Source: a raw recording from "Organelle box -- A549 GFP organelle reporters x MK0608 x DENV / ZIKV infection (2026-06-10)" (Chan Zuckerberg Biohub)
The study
Live A549 human lung adenocarcinoma cells carry one GFP organelle marker and one mCherry virus reporter. Wells are infected or not, with MK-0608, an inhibitor of viral genome replication, or its solvent DMSO. The collection lets organelles be compared across infection and drug.

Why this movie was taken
It is an uninfected, DMSO vehicle control. Top left: GFP-TOMM20, marking the mitochondrial outer membrane. Top right: label-free phase, one plane. Bottom left: mCherry pAL17, a ZIKV translocation sensor; from general knowledge, such sensors are anchored in the endoplasmic reticulum and enter the nucleus once viral protease cuts them. Bottom right: merge, GFP green, mCherry magenta. Spinning-disk confocal; 0.352 µm per pixel; four frames, 0, 6, 12 and 18 h after the first. GFP is a maximum projection that may miss part of the cell depth. Fluorescence is reduced in size, at gamma 0.7 and fixed contrast; the brightest parts can saturate. Bleaching, drift and focus are uncorrected. Cells may move, divide or detach unseen between frames.

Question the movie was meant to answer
Without virus or drug, how do the mitochondria, the sensor's distribution and the cells look over 18 h, and does anything change?

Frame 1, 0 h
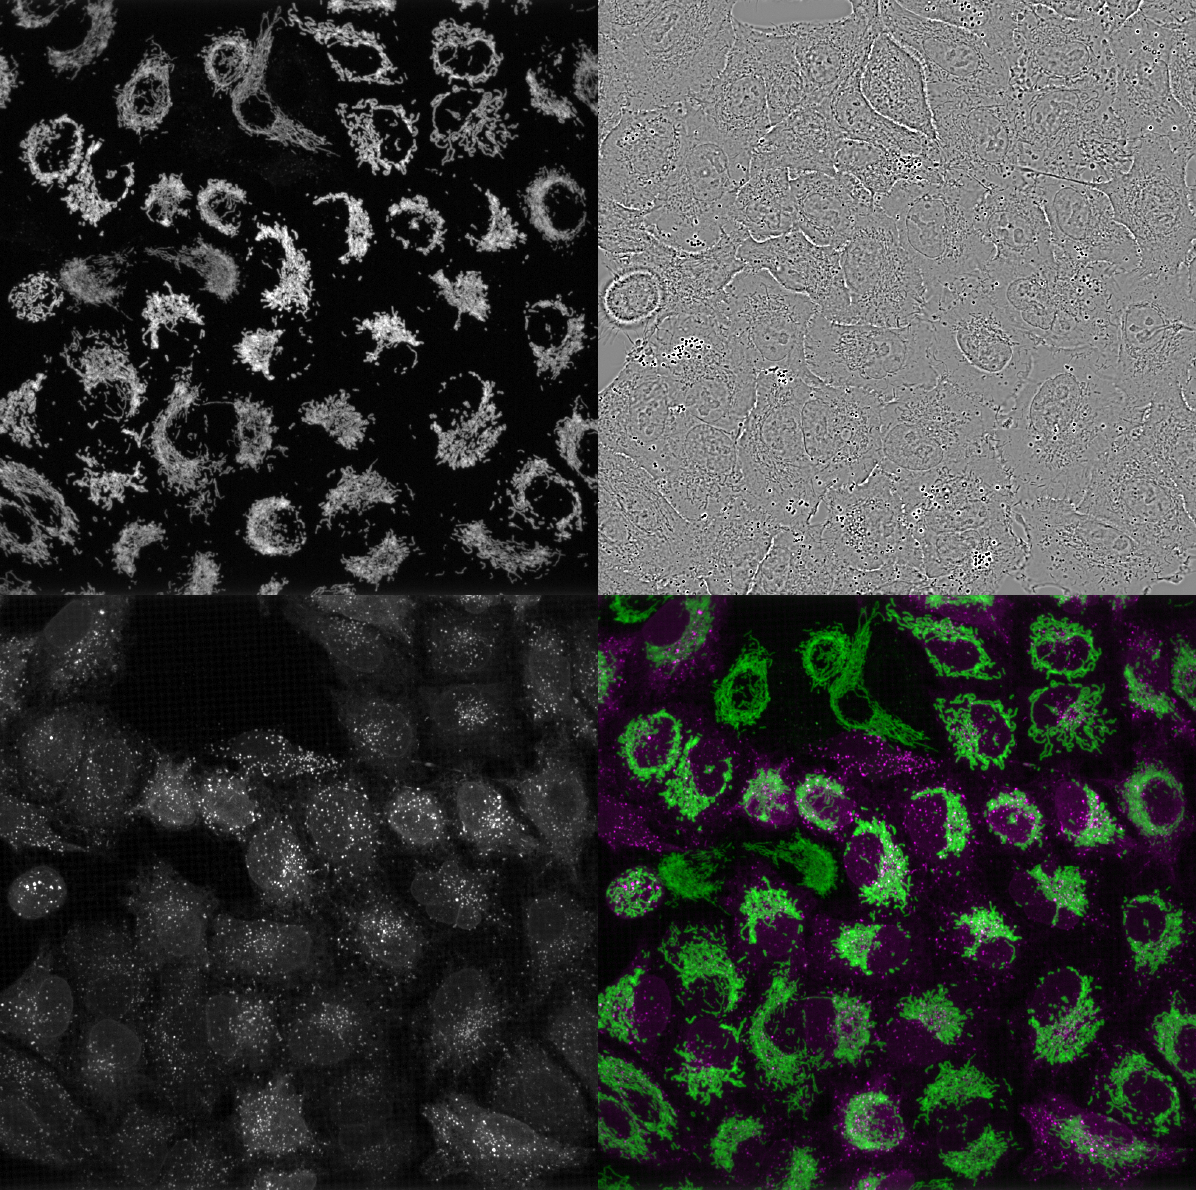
These A549 cells form a nearly confluent epithelial sheet, in which mitochondria supply ATP and metabolites and constantly fuse, divide and travel along microtubules. TOMM20, an import receptor, outlines their outer membrane. The ZIKV sensor should stay tethered to the ER unless viral protease cuts it and frees mCherry to enter the nucleus, as a similar flavivirus reporter does (PMC9640912). With neither virus nor drug, this well asks how much organelles and sensor vary on their own.

At the start the cells look healthy: they are mostly flat and spread in phase, with cell-free gaps covering only about 1% of the field. Their mitochondria are mainly short to medium tubules gathered around the nucleus, often as a crescent on one side, probably around the microtubule-organizing centre. One round cell at the sheet's edge has mitochondria dispersed throughout its volume, consistent with mitosis, though loosening attachment could look similar.

The sensor appears as a faint haze plus bright puncta, possibly lysosomes, where mCherry cut from fusion proteins can survive and accumulate (PMC10085801). Many nuclei carry a fine sensor rim, as expected for ER continuous with the nuclear envelope. Most are also somewhat brighter than the thin cytoplasm around them, so modest nuclear signal exists without infection and cannot by itself indicate cleavage. Expression is uneven: one upper group and a facing pair have almost no sensor and dimmer mitochondria. A few cells in the upper group lack both markers, and a puncta-rich neighbour has almost no TOMM20 signal, so the two markers can be lost separately.

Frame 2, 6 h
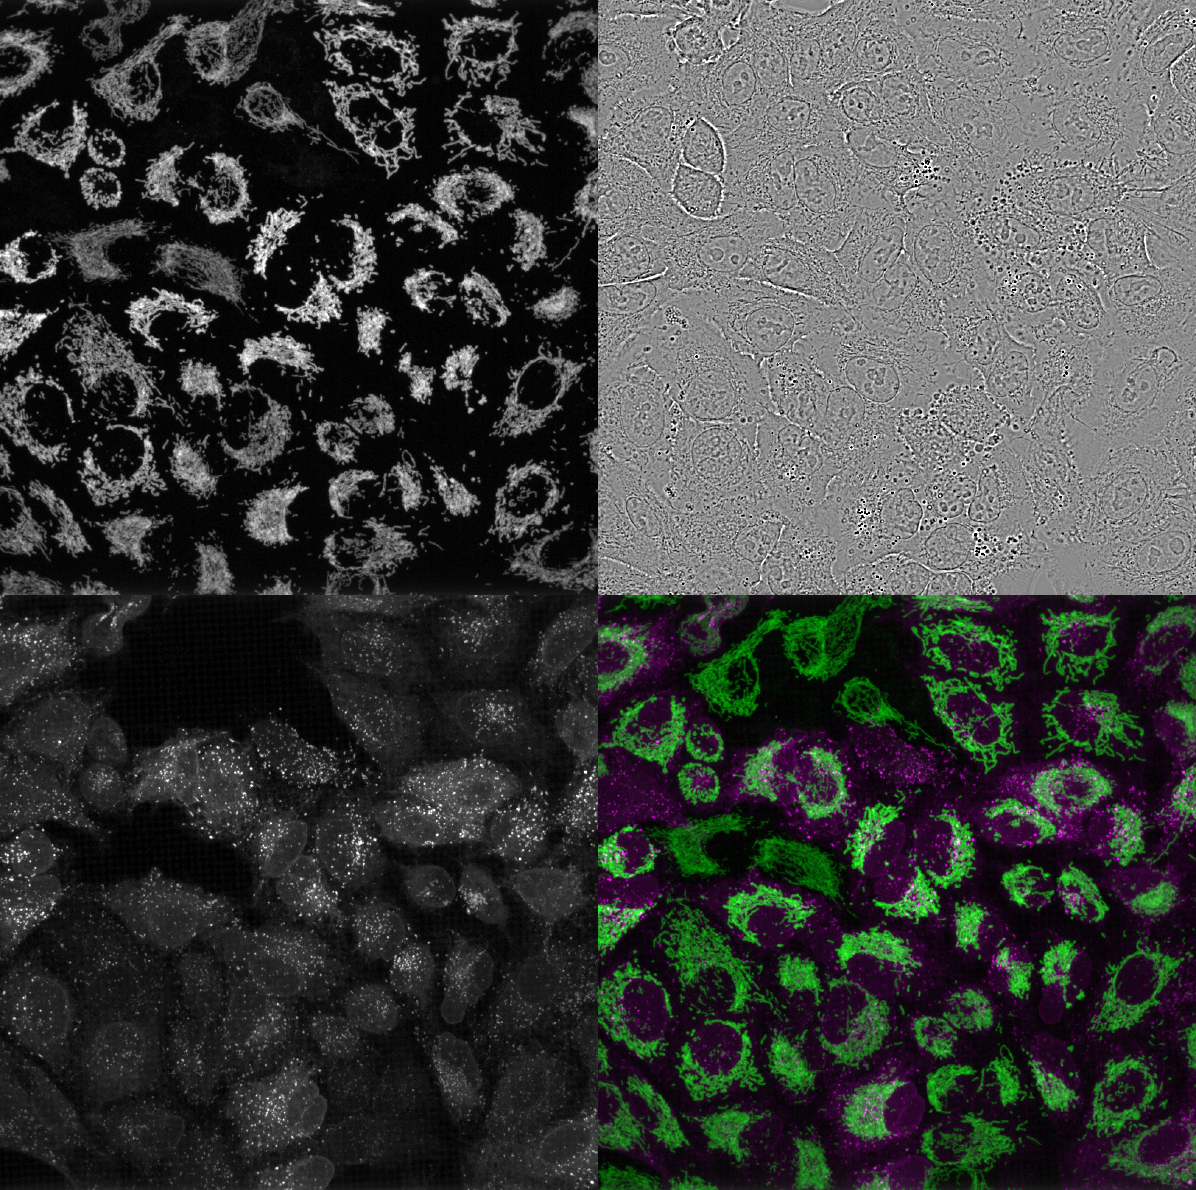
The sheet is growing and rearranging. Two small, rounded cells now press against each other, each with a refractile edge in phase and its own ring of mitochondria around a dark centre. They are most likely daughters of a recent division, each with a share of the mitochondria, though the division fell between frames. A second pressed pair, lower in the sheet, is ringed by refractile blisters, probably the surface blebs of cells that have just divided and not yet re-spread. The tense, refractile cell without either marker at 0 h has been replaced by two unlabelled nuclei, so it too probably divided. The round cell at the edge is gone from its place; two flatter, puncta-rich cells lie nearby and could be its daughters, but it may simply have moved. Spreading cells have closed about half of the cell-free area.

Mitochondria have been redistributed as cells move, but remain tubular and perinuclear, with no general fragmentation or swelling. The low-sensor pair is still recognizable by its fine, dim mitochondria, so that difference is stable over 6 h.

The sensor keeps its haze and puncta, and nuclei stand out only modestly, as before: no shift across the sheet toward the nucleus. Small refractile droplets, perhaps lipid or vacuoles, or debris on top, were already clustered on some cells at 0 h; they have moved to different cells rather than become more numerous.

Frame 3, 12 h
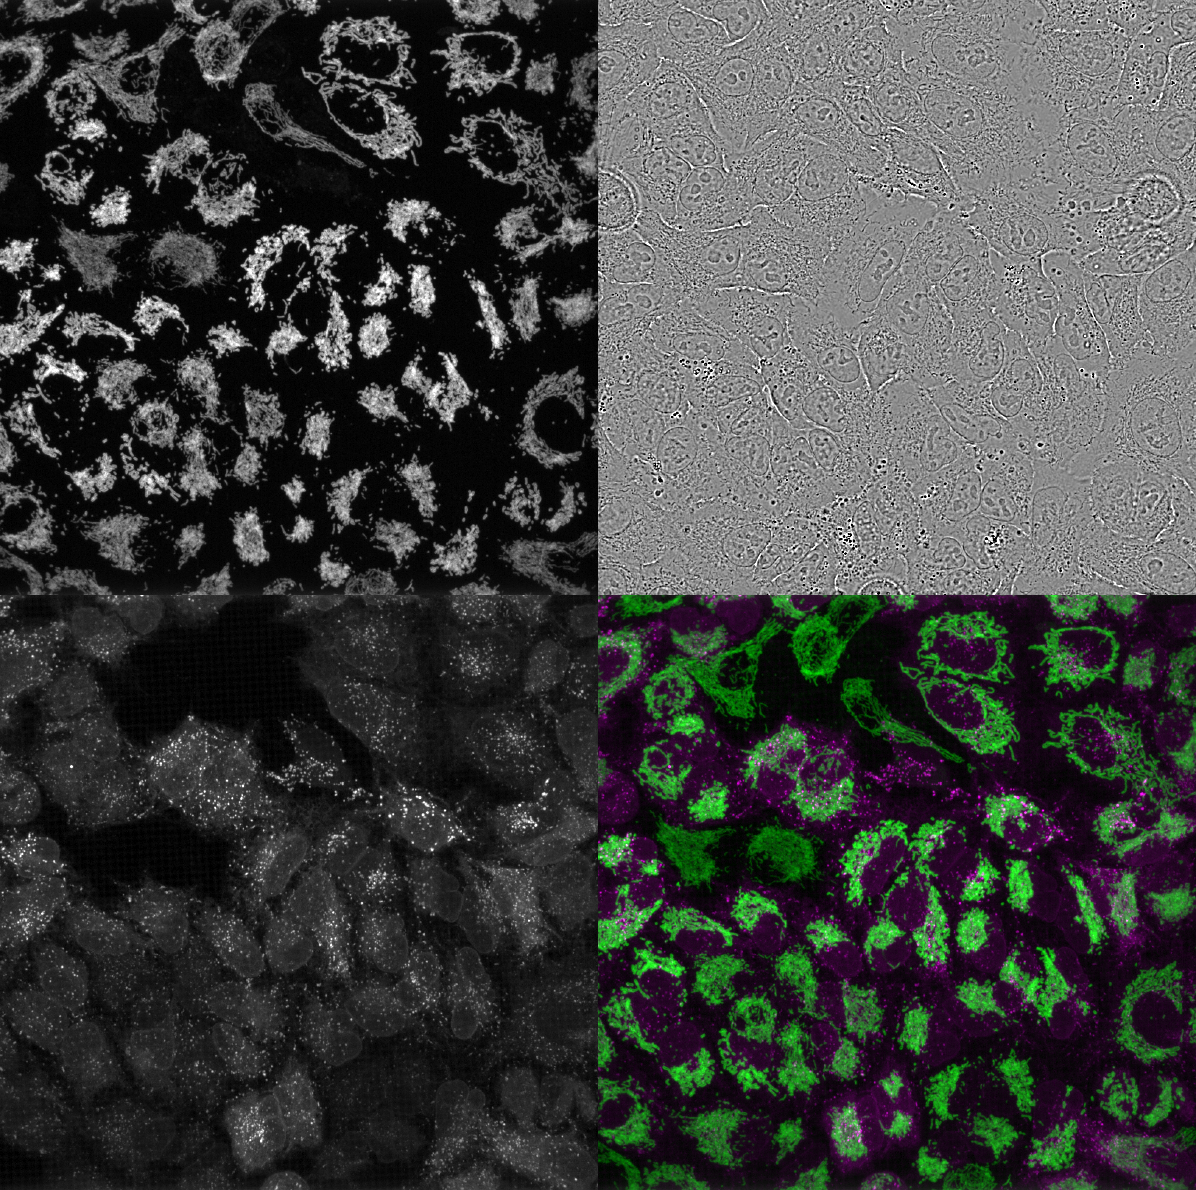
Proliferation without virus or drug keeps packing the sheet. The rounded pair seen at 6 h has flattened into the surrounding epithelium, as daughters re-spreading after division would, and the pressed pair that was ringed by blisters is now two flat cells with smooth margins. One division may be caught nearly in progress: where a single broad cell lay at 6 h, near the sheet's lower edge, two mitochondrial groups now lie side by side within one rounded outline, and a dark cleft parts their sensor haze. Lower in the sheet, several broad mitochondrial networks have given way to smaller, closer-set clusters, probably through division and crowding. New round, refractile cells at opposite sides of the sheet could be entering mitosis or detaching; one of them carries sensor but no visible TOMM20.

Mitochondria follow the space each cell has: crowded cells hold compact clumps, while spread cells keep long tubules around the nucleus. Short, separate pieces still make up only about 4% of the mitochondrial area, as at 6 h, so the clumping reflects crowding and the cell cycle more than fragmentation, and overlap in the projection exaggerates it. The low-sensor pair still has fine, dim mitochondria, but one cell's network has rounded.

The sensor remains haze and puncta, brightest in a few cells, with no sheet-wide nuclear shift. The blisters and droplets of 6 h have gone from around those cells, although a dense droplet cluster persists in a cell near the lower edge; neither has been followed by visible damage.

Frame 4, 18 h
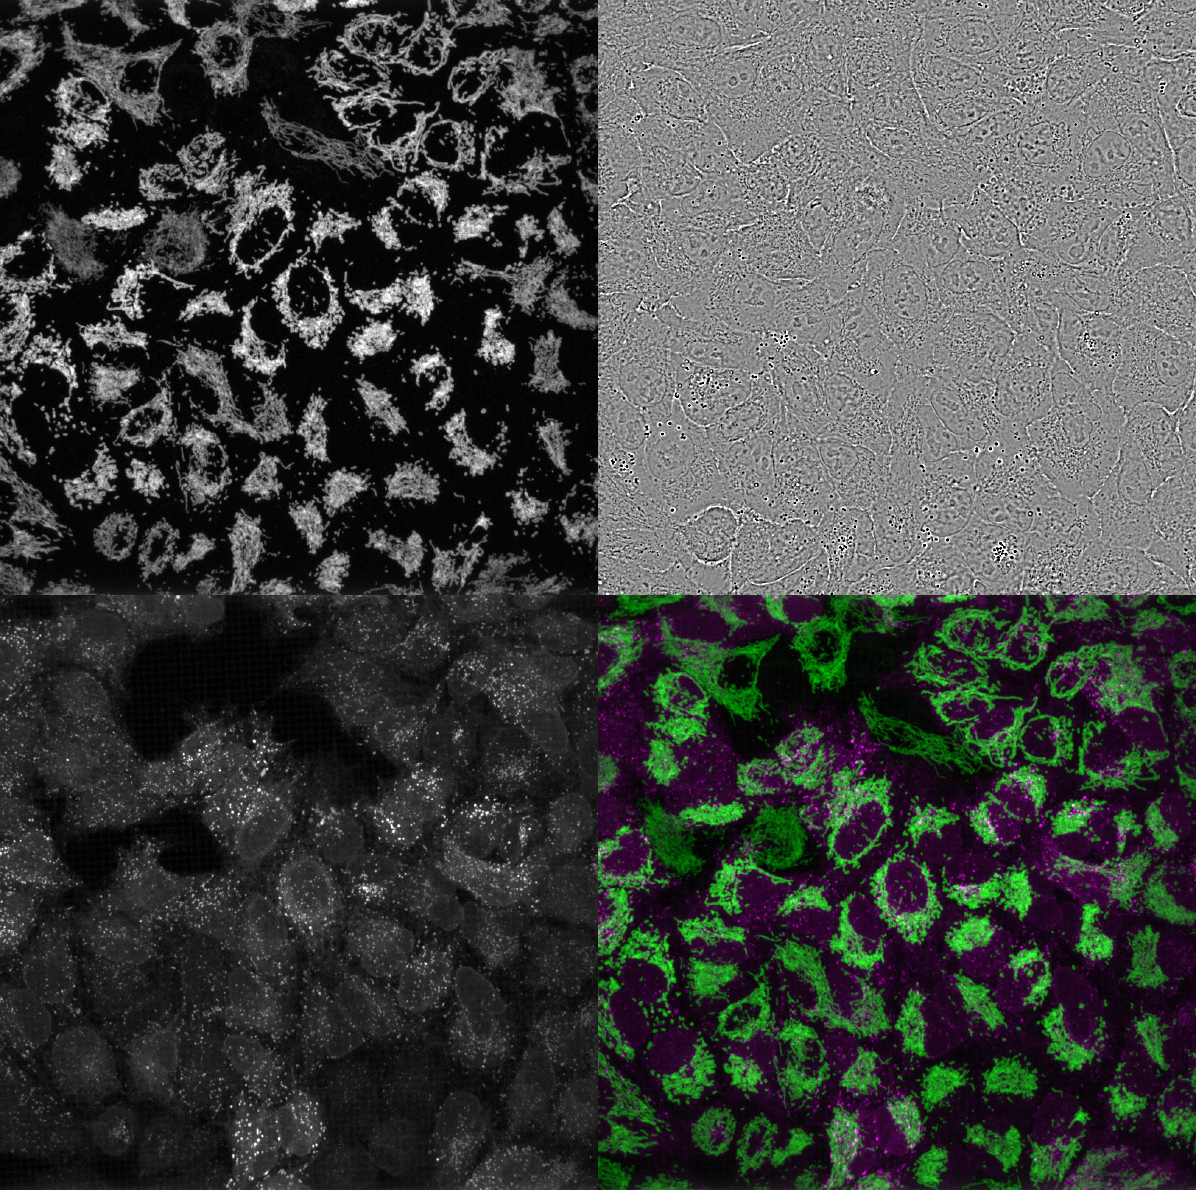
The sheet keeps dividing and remodelling, with no sign of widespread death and no cell-free gaps left. Where four broad cells with distinctively long mitochondrial tubules lay at 12 h, about eight nuclei now sit in smaller but still long-tubed networks, probably because these look-alike neighbours divided at nearly the same time, though other cells could have moved in. Both round cells seen at 12 h are gone, with flat epithelium in their places, which favours mitosis over death but does not exclude detachment. A new pair near the sheet's lower edge, each with a small mitochondrial ring and one still rounded and refractile, looks like recent daughters. The two mitochondrial groups that shared one outline at 12 h are no longer enclosed together, as expected if that cell finished dividing.

Near the centre, one-sided mitochondrial arcs have given way to rings around nuclei, while an elongated low-sensor cell has fanned its tubules into long parallel strands, probably along microtubules. Short pieces remain common in some cells, but their share of the mitochondrial area is unchanged, so there is no sheet-wide fragmentation.

The fine, dim low-sensor pair persists, so that difference probably reflects stable expression. Many nuclei still show sensor modestly above the surrounding haze, no more than at 0 h, and there is no general nuclear shift: over 18 h, this control varies mainly through growth, movement and uneven expression.

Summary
The A549 cells form an epithelial sheet that divides and re-spreads while its TOMM20-marked mitochondria are repositioned around nuclei. Hand counts give about 50 recognizable nuclei at 0 h and about 75 at 18 h, and cell-free gaps shrink from about 1% of the field to none. At 0 h the mitochondria were mainly perinuclear tubules, often on one side of the nucleus, and one round cell was possibly mitotic. By 6 h two pressed-together pairs, most likely new daughters, had appeared, one still ringed by probable surface blebs. By 12 h both had flattened and the sheet was more crowded; many cells held compact mitochondrial clumps, other cells had rounded, and one rounded outline held two mitochondrial groups, probably a cell finishing division. By 18 h another likely daughter pair had appeared, and about eight nuclei occupied the place of four broad cells. Their networks still carried long tubules, so crowding alone does not set mitochondrial shape.

The translocation sensor, probably ER-anchored, remained a haze with puncta throughout. Most nuclei were modestly brighter than the thin cytoplasm around them at 0 h and no brighter at 18 h; sensor-poor cells persisted. Divisions were inferred from before-and-after frames, not watched.

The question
Largely answered for this field. Without virus or drug, the cells stay attached and proliferate, with no widespread death. Mitochondria change in arrangement, from broader networks at 0 and 6 h to more compact ones in crowded areas at 12 and 18 h, but short separate pieces stay at 4 to 5% of mitochondrial area. The sensor shows no progressive nuclear accumulation: the median nucleus was about 1.3 times its surroundings at 0 h and 1.1 times at 18 h, whereas in an infected DMSO field of the same set the brightest nuclei reached several times theirs by 18 h. That modest ratio, which cell thickness could produce, is the background for infected wells. Six-hour gaps hide divisions, detachment and brief mitochondrial changes. One field, projection overlap and uncorrected bleaching prevent firm conclusions about rates or intensities, and DMSO's own effect cannot be judged without an untreated well.

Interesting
1. The two reporters vary separately. Sensor-poor cells, in the central pair and an upper group, have mitochondria about a quarter to a third dimmer than sensor-positive cells in all four frames. Yet some sensor-positive cells are equally dim, the gap is smaller in another field of this well, a few cells lack both markers and a puncta-rich cell lacks TOMM20. Mixed integration or silencing is likelier than an effect of the sensor on mitochondria, with moderate confidence. Sort cells by both reporters, then compare endogenous TOMM20 and mitochondrial mass.

2. Long tubules persist in the roughly eight nuclei's worth of cells that replaced four broad ones by 18 h. Daughters may inherit a fusion-favouring state and divide nearly in step as a clone, or a local signal may maintain it. Confidence is low without lineage. Track divisions every few minutes and measure network length and fusion using photoactivatable matrix GFP.

3. A sensor-bright cell near the lower edge at 0 and 6 h appears as two adjoining bright cells at 12 and 18 h. Expression and puncta may pass to both daughters, moderately likely, though a neighbour could have moved in. Track lineages, and co-stain puncta for LAMP1 to test for lysosomes.

